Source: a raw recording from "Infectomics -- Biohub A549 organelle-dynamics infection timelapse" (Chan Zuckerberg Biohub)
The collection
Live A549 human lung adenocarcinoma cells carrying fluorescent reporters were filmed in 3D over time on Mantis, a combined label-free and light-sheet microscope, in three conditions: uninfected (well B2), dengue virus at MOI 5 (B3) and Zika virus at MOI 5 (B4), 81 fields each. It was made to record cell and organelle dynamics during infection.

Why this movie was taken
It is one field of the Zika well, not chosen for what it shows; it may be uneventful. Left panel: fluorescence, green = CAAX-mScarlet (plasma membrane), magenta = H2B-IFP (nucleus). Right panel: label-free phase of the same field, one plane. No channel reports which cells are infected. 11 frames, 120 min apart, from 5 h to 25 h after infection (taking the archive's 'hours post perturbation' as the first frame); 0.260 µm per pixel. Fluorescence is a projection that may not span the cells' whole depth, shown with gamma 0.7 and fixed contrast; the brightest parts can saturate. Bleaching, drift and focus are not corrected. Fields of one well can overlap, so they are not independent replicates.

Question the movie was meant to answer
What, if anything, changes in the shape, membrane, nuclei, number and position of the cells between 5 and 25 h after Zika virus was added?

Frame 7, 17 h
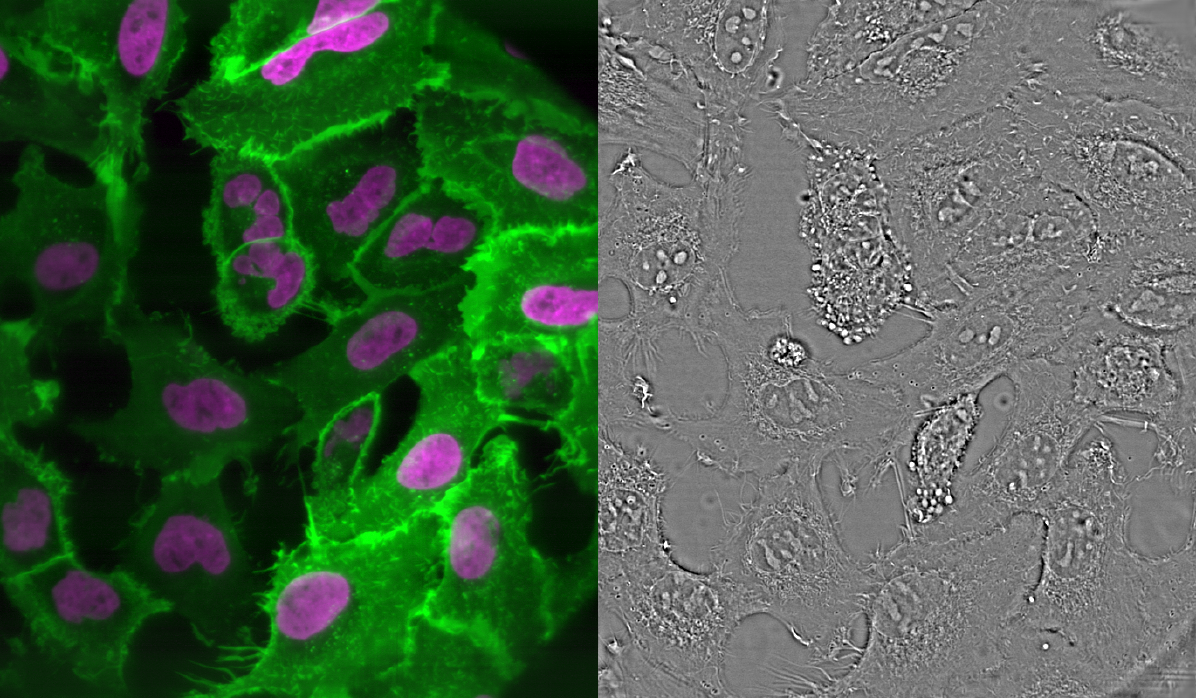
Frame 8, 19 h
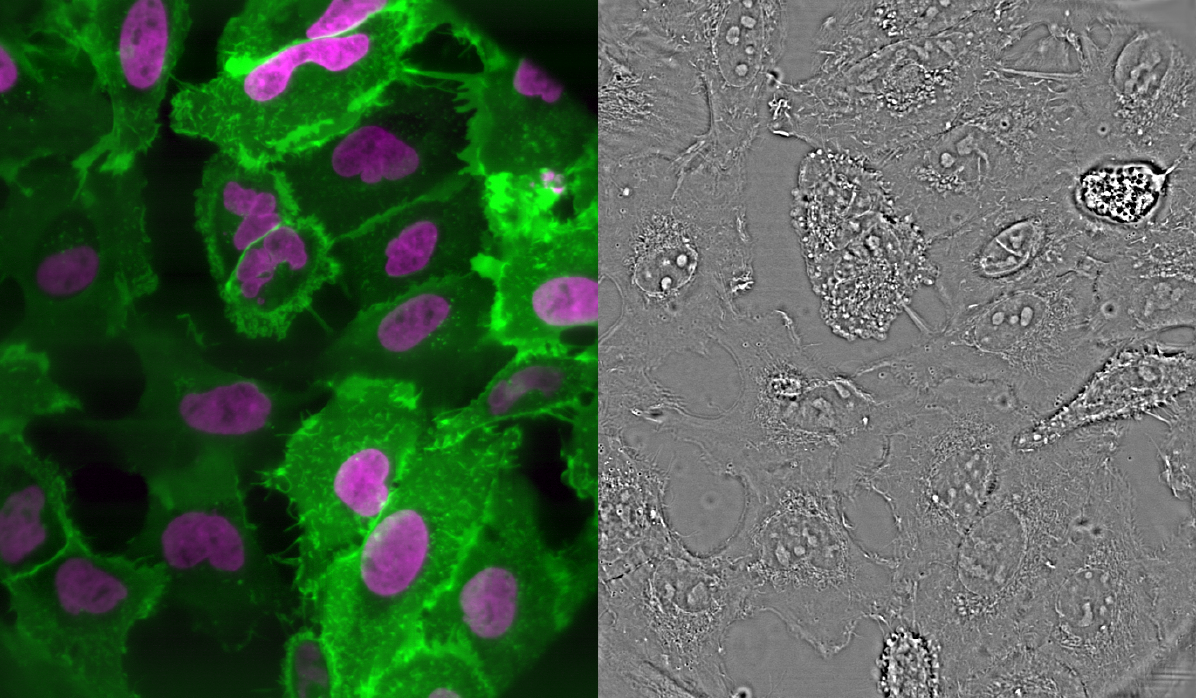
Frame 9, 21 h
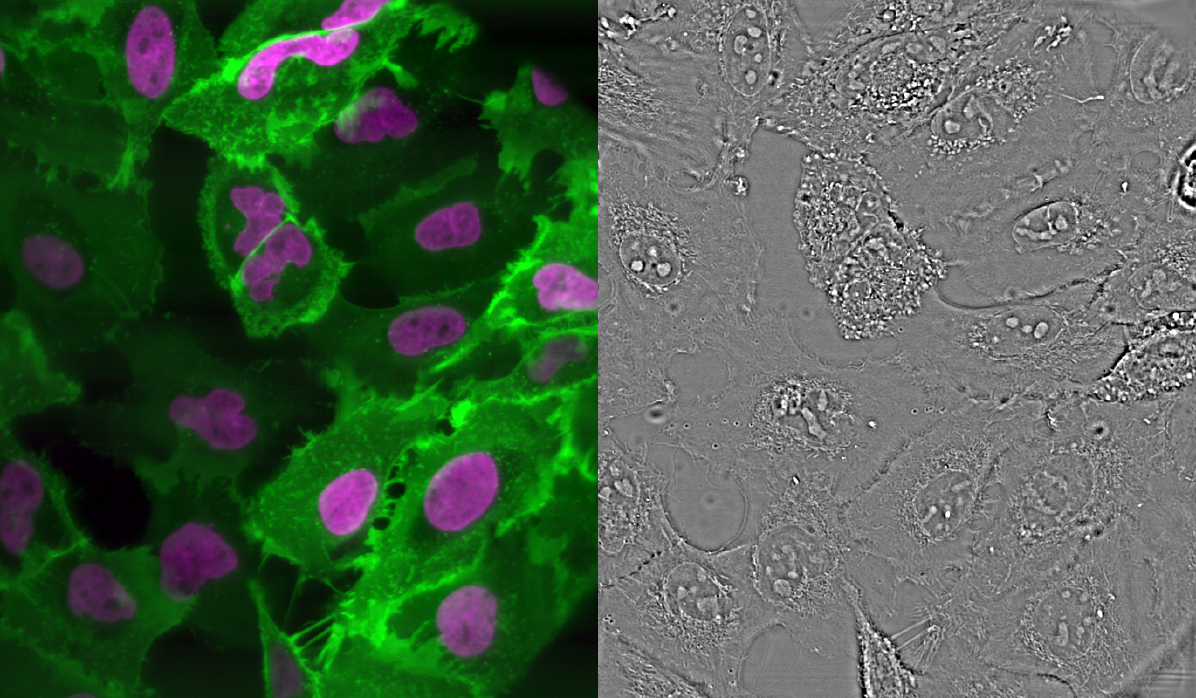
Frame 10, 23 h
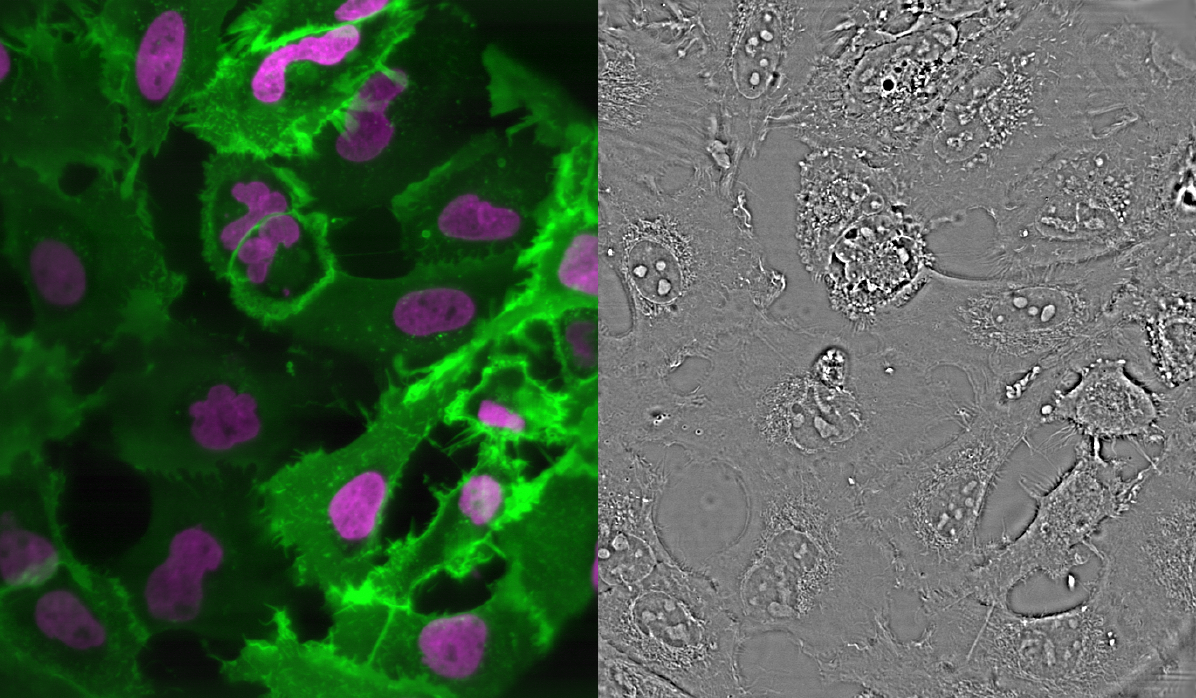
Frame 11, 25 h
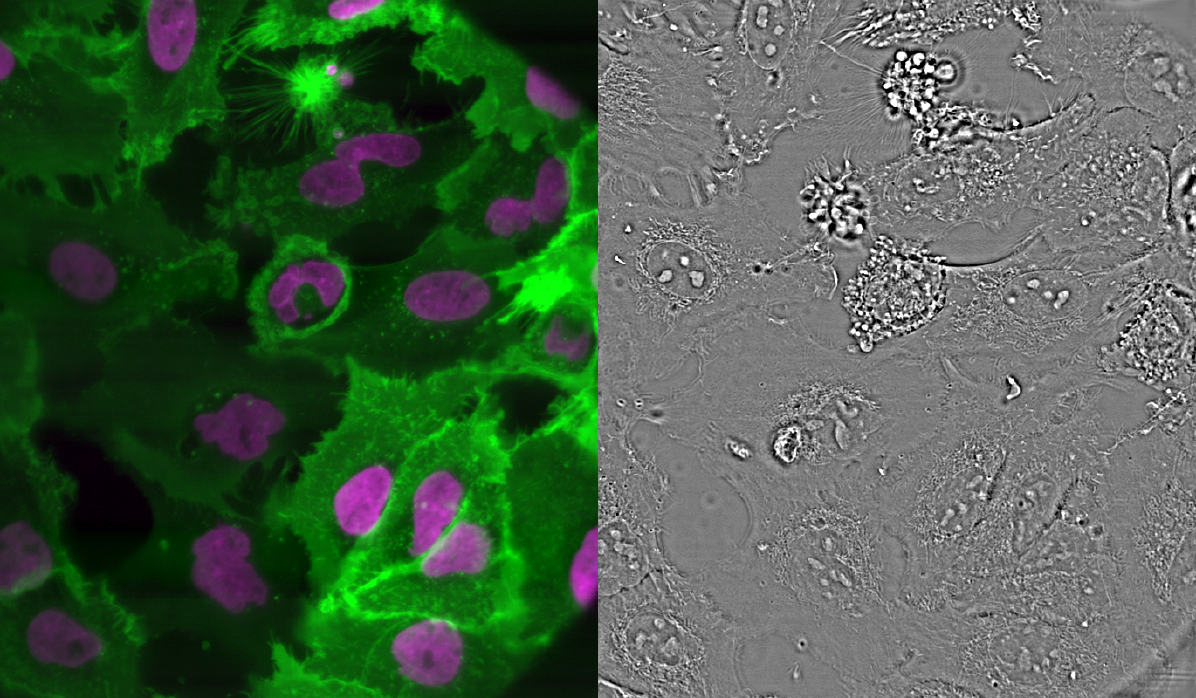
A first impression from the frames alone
A granular body in phase stays at the central nucleus before and while that nucleus becomes lobed. Seen: from 17 h a small, dark-rimmed granular body lies on or beside the central nucleus in phase. It is still there at 19, 21, 23 and 25 h, while the nucleus goes from oval (17-19 h) to lobed (21 h) to rosette-like (23-25 h). It has no obvious matching CAAX or H2B structure. The notes describe the lobing but not this body. Inference: an object that follows one nucleus for 8 h and precedes its deformation is a candidate local cause. It could be an engulfed apoptotic fragment, debris stuck to the upper surface, or a vacuole cluster in the perinuclear zone. This offers a phagocytic or mechanical alternative to a viral compartment. The association may be coincidence, since this is one cell and one phase plane.

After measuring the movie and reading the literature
Grainy clump near a nucleus notched since division
A dark grainy clump wanders around one nucleus for hours while it becomes lobed, but both that nucleus and its apparent sister, which has no such clump, were notched when first seen after dividing, so a clump is not needed for misshaping, although it may add a local dent.

What cannot be decided comes first. The 3D stack is not available, so whether the granular body lies in, on or under the cell is untested, and no cause was tested. One check also went against me: the body lies near a notch of the nucleus in 7 of 8 frames, which only 3.1% of rotations of its track match. A local dent by the body therefore stays possible.

The body is real and beside the central nucleus in 5 of 5 frames from 17 to 25 h. It is there earlier too: on this nucleus from 11 h, and probably at the edge of the mother cell at 5-9 h. It wanders round the nucleus. A faint H2B haze marks it in two frames but not in two others, so calling it cell debris is an inference.

The nucleus was misshapen before the stated start. Between 9 and 11 h a large smooth nucleus is replaced by two small ones. Both, 2 of 2, are already notched. Only one carries the body. The other has no such body in phase, yet stays notched to 25 h, with solidity down to 0.87. One body-free sister is a small control, but it shows that a visible body is not required. The focal nucleus also smooths at 15-19 h while the body stays, and then lobes again; that late rosette is not explained.

A thin H2B line joins the sisters at 11 and 13 h. No displaced path away from it was as strong, including several hundred on equally bright membrane. It is weak at 15 h and absent at 17 h. It is probably a chromatin bridge. I do not claim that it bent the nuclei: daughters of other divisions, including uninfected ones, also look notched soon after dividing, and small nuclei are notched more often in all three conditions.

In one of two uninfected movies a similar body sits beside a nucleus for about 10 h; the shallow dent beside it disappears. This argues against a body specific to virus. An automatic score linked nearby texture with lobing in Zika and dengue fields, but it mostly picked whole granular cells. Late lobing was about twice as common in three Zika fields as in two uninfected ones, from one well each, so it is a lead only.

The record reports no results. The nearest paper opened describes deformed nuclei with chromatin bridges. What is left is one instance, not a new principle.

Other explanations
Rival 1, body dents the nucleus: local contribution about 30%, main cause of the rosette about 10%. For: body within 30 degrees of a notch in 7 of 8 frames (4-11, all but 6); rotating the whole body track gives a mean of 2.5 and reaches 7 in 3.1% of rotations. The 30 degree limit was chosen after seeing the angles, and one persistent notch near 113-142 degrees drives much of it. At frame 9 the largest notch is the near one; an uninfected body sits in a dent. Against: at frames 10 and 11 the near notch is the smallest of three; the nucleus smooths in frames 6-8 with the body there; the sister lobes without one; the uninfected nucleus rounds up beside its body.
Rival 2, viral replication compartment: about 8%. Against: a similar object in 1 of 2 uninfected movies, dark sharp edge, wandering, likely present at 5 h. Infection of this cell is unknown.
Rival 3, infection-driven lobing: about 20% as contributor to the late rosette. Late fraction with solidity <0.93: Zika 0.32, 0.35, 0.34; uninfected 0.16, 0.11; dengue 0.16. One well per condition, repeated nuclei.
Rival 4, chromatin-bridge tension: about 25%, see above.
Rival 5, projection or one phase plane: cannot make crisp lobes seen in H2B and phase in several frames, but can make an object above or below the cell look as if it touches the nucleus, and can hide a body at the sister. The 2 h sampling can link two different objects as one.

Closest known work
Nearest: PMC12528419, opened at passages: cells with intact chromatin bridges have deformed nuclei under tension. Same: bridged daughters with altered nuclei. Differs: elongation along the bridge, not notches or late rosettes; no virus.
PMC5180086, opened at passages: live H2B imaging of Zika-infected neural progenitors shows laggards, multipolar divisions, micronuclei. Differs: cell type, 24-72 h, no later nuclear lobing in passages read.
PMC7448217, opened at passages: airway epithelial cells engulf apoptotic cells. Differs: primary cells, flow assays, no nuclear shape.
PMC13517270, PMC10754076 and PMC10322708: opened, my search words found no match; known from abstracts only (flavivirus perinuclear compartments; chromosome bridges).
Left as new: only this single instance, a debris-like body beside one of two H2B-linked, notched sisters. No new principle is shown.

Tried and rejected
Body-by-lobing association across movies (texture cluster >15 µm² near the nucleus): Zika lobed 59/125 with and 42/282 without; uninfected 14/106 and 38/220; dengue 8/20 and 12/74 (sums of). This goes against my reading in Zika and dengue. In the most textured cells Zika still gives 44/77 against 14/54, uninfected 11/83 against 27/121. A montage of 20 Zika hits is mostly whole-cell granularity, nucleoli and edges, with the focal cell the clear discrete body. The score does not isolate bodies, so it neither supports nor excludes the idea.
Notch texture over the remaining ring: field medians 0.95-1.09; above 1.3 in 0.23 of lobed nuclei in the main movie and 0.03-0.17 elsewhere, which mildly favours the body. Focal nucleus above 1.3 in 4 of 7 measurable frames, body-free sister in 4 of 8.
Small nuclei (90-190 µm²) are notched more often than larger ones: Zika 38/107 against 63/300, uninfected 15/69 against 37/257, dengue 12/29 against 8/65. This agrees with post-division notching, but out-of-focus or clipped nuclei may contribute.
Earlier thread test was weaker: rows beyond CAAX-matched p99 were 5 of 5 in frame 4 (the last barely), 3 of 11 in frame 5, 1 of 12 in frame 6; replaced by a check. A first version of that null included paths on the tether itself.
A check gave no output. Daughters in a check and the uninfected body in a check were judged by eye.

